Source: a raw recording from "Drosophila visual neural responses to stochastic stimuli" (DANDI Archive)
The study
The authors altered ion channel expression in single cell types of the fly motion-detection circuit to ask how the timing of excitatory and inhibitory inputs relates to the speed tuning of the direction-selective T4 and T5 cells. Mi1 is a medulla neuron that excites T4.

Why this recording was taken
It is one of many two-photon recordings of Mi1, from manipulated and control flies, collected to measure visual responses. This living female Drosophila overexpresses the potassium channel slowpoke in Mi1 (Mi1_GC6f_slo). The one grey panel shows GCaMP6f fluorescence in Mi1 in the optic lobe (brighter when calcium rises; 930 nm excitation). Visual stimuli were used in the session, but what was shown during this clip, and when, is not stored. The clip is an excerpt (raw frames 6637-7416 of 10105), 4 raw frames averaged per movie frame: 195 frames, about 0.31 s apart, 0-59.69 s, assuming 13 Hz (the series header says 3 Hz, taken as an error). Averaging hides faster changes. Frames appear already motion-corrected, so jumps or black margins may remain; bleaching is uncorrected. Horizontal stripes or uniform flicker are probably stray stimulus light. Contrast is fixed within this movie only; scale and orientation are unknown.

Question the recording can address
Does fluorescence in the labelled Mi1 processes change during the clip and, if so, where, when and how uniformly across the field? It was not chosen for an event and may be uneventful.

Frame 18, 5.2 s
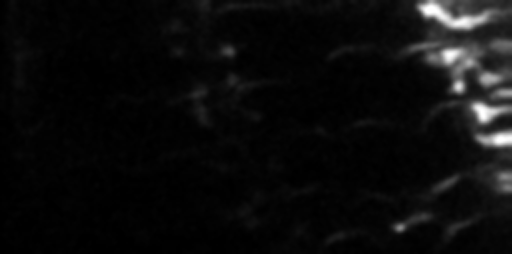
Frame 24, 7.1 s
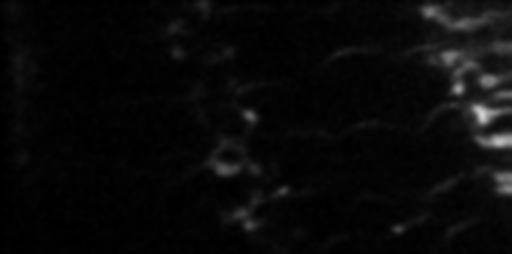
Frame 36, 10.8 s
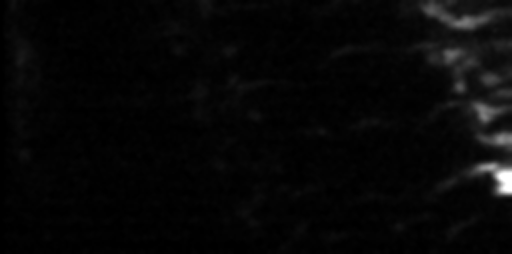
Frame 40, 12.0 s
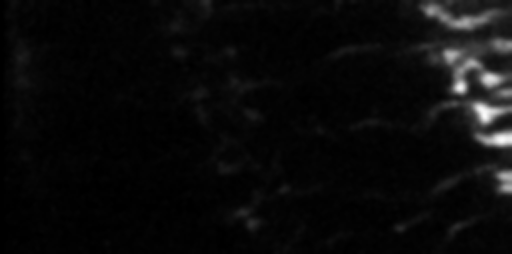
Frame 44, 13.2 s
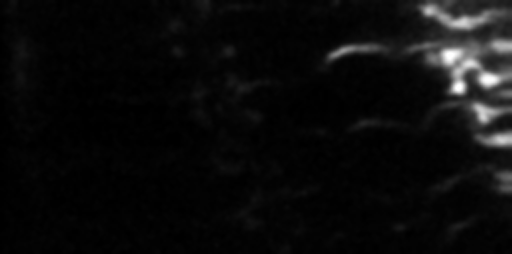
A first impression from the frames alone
A multi-cell recruitment order seems to replay about every 19-20 s, two of the shared 10 s cycles. Seen in frames and timed in the notes: around 21.5 s and again around 40.9 s the ring and edge pair light up, then the round swellings and arch (22.2; 42.5 s), then the forked branch with its curved neurite and the far-end process (23.1-23.7; 43.1-44.0 s), and finally the branched cluster (about 24.3; 43.1-43.4 s). A partial match comes earlier: ring already high at 0 s, edge pair 2.5 s, round swellings 3.1 s, cluster 3.4-3.7 s. The notes treated the flares as separately timed on top of a 10 s rhythm and did not compare alternate cycles. Inference: the seemingly irregular column activity may be largely a repeated spatiotemporal input, such as a frozen noise sequence or two alternating epochs, read out reproducibly by each column. The match is imperfect: the hooked neurite is bright at 23.1-23.7 s but not at 42.5-44.0 s, and the lags differ by up to about a second. With only two full repeats, coincidence is possible.

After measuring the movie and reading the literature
Repeating flare order only partial, cause untested
In one minute of fly-brain imaging, some nerve-cell branches brighten again in a similar pattern about 20 seconds later, but others do not, so a replay of the whole sequence is not shown; what is firm is a roughly 10-second cycle in the average signal of all six movies, probably set by the visual stimulus.

Mi1 cells sit one per column in the fly medulla and carry local brightening to T4. In this clip separate Mi1 processes flare at different times, and the first reader saw an order near 21-24 s that seemed to return near 41-44 s.

The full replay is not shown. Five of eight named processes have similar time courses 20 s apart; far end, ring and cluster, three of eight, do not. The first steps, ring, edge pair and swelling, keep their order in two of two runs; the cluster changes place and the hooked neurite is missing from the second. At the claimed lag the template match is no better than shifted traces give (p 0.13 for both sets), and alternate cycles are no more alike than neighbouring ones (p 0.2-0.5), though five cycles give little power.

Some measurements point the other way and must stand. For twelve separate processes the best-matching pair of windows in the whole clip lies 19.7 s apart (p 0.01); dropping the hooked neurite gives a match of 0.59, p 0.005 after correcting for the choice; and bright-layer similarity is highest at 20 s. The same search is not significant for the eight named processes (p 0.16), the five bright ones (0.25) or the seven outside (0.11). With about two runs of 20 s, many tests and hand-chosen processes, I call a partial repeat possible, about 20%.

The firm result is a population cycle of about 10 s, in six of six movies, including two of two controls. The common timing across flies suggests the stimulus as its source; this was not tested, since the stimulus is not stored. It explains why lags of 10, 20 and 30 s are about equally good for the twelve processes. Ring and cluster show no significant 9-11 s power, though one nearby spot does (p 0.046).

Could processing have made it? Averaging four frames limits timing to 0.31 s and can blur or tie the order of near-simultaneous flares, but cannot make a 20 s lag. A single optical section shows parts of cells, and several processes may belong to one cell. The one-minute excerpt leaves only about two runs, which is the main reason chance survives. Drift was at most 1.4 px; spill between bright neighbours was not measured.

The nearest paper opened, PMC13211874, drives Mi1 with independent noise bars and full-field flashes; it reports no such order in the passages read. The source paper could not be opened. What is left as new is a partial recurrence in one clip, probably a property of the stimulus. The whole recording and its stimulus log would settle it.

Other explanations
1. Partial 20 s repeat (two alternating epochs, or a repeated sequence seen by only some columns): about 20%. For: checks as above. Against: 3 of 8 named processes fail; template at the claimed lag p 0.13; alternate cycles p 0.2-0.5; 0 of 5 other movies. The injected-repeat control shows only that a repeat in all 12 processes would be detected; it does not exclude one in a subset.
2. Frozen sequence every 10 s: about 3%. On-phase residual patterns of neighbouring cycles do not correlate.
3. Repeat at about 31 s: about 5%. The 30 s lag passes block shuffle in main and windows at 8-9 s match 31.1-31.4 s later (r 0.57-0.60); chosen after looking.
4. Artefact of drift, focus, saturation or neuropil spill: about 2% as the whole cause. Drift at most 1.4 px, saturation 0.03% of pixels; spill between bright neighbours was not measured and would inflate counts of matching processes.

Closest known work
PMC13211874 (passages opened): two-photon GCaMP6f in Mi1, ternary white noise of 12 independent bars at 20 Hz for 500 s plus full-field flashes. Same: cell type, indicator, noise-driven local responses. Differs: no slowpoke manipulation, no 10 s cycle or recurring order across columns in the passages read. PMC8371135 (passages opened): Tm9, ternary noise and 2 s flashes with 4 s background; different cell. PMC9474608 (source): not openable. Left as new: at most a partial 20 s recurrence in one clip, which would most likely describe the stimulus.

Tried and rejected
Kept as evidence both ways: template at the claimed lag, leave-one-out with correction, whole-clip best pairs, lag profiles by layer, block shuffles, whole-cycle shifts, cycle permutation. Withdrawn from the first version: 'not real' and 'three tests show chance' (they tested the best match anywhere, not the claimed lag, and overlooked the rise to 0.53-0.59 on dropping the hooked neurite, already visible); 'a strong repeat is excluded' without limiting it to all processes; 'under 1% of variance at 10 s' for ring and cluster, which held only at exactly 10.0 s (maximum over 9-11 s is 6.6% and 3.5%). Process positions and time windows were hand-chosen. A check ended in an error before its last part, rerun in a check.

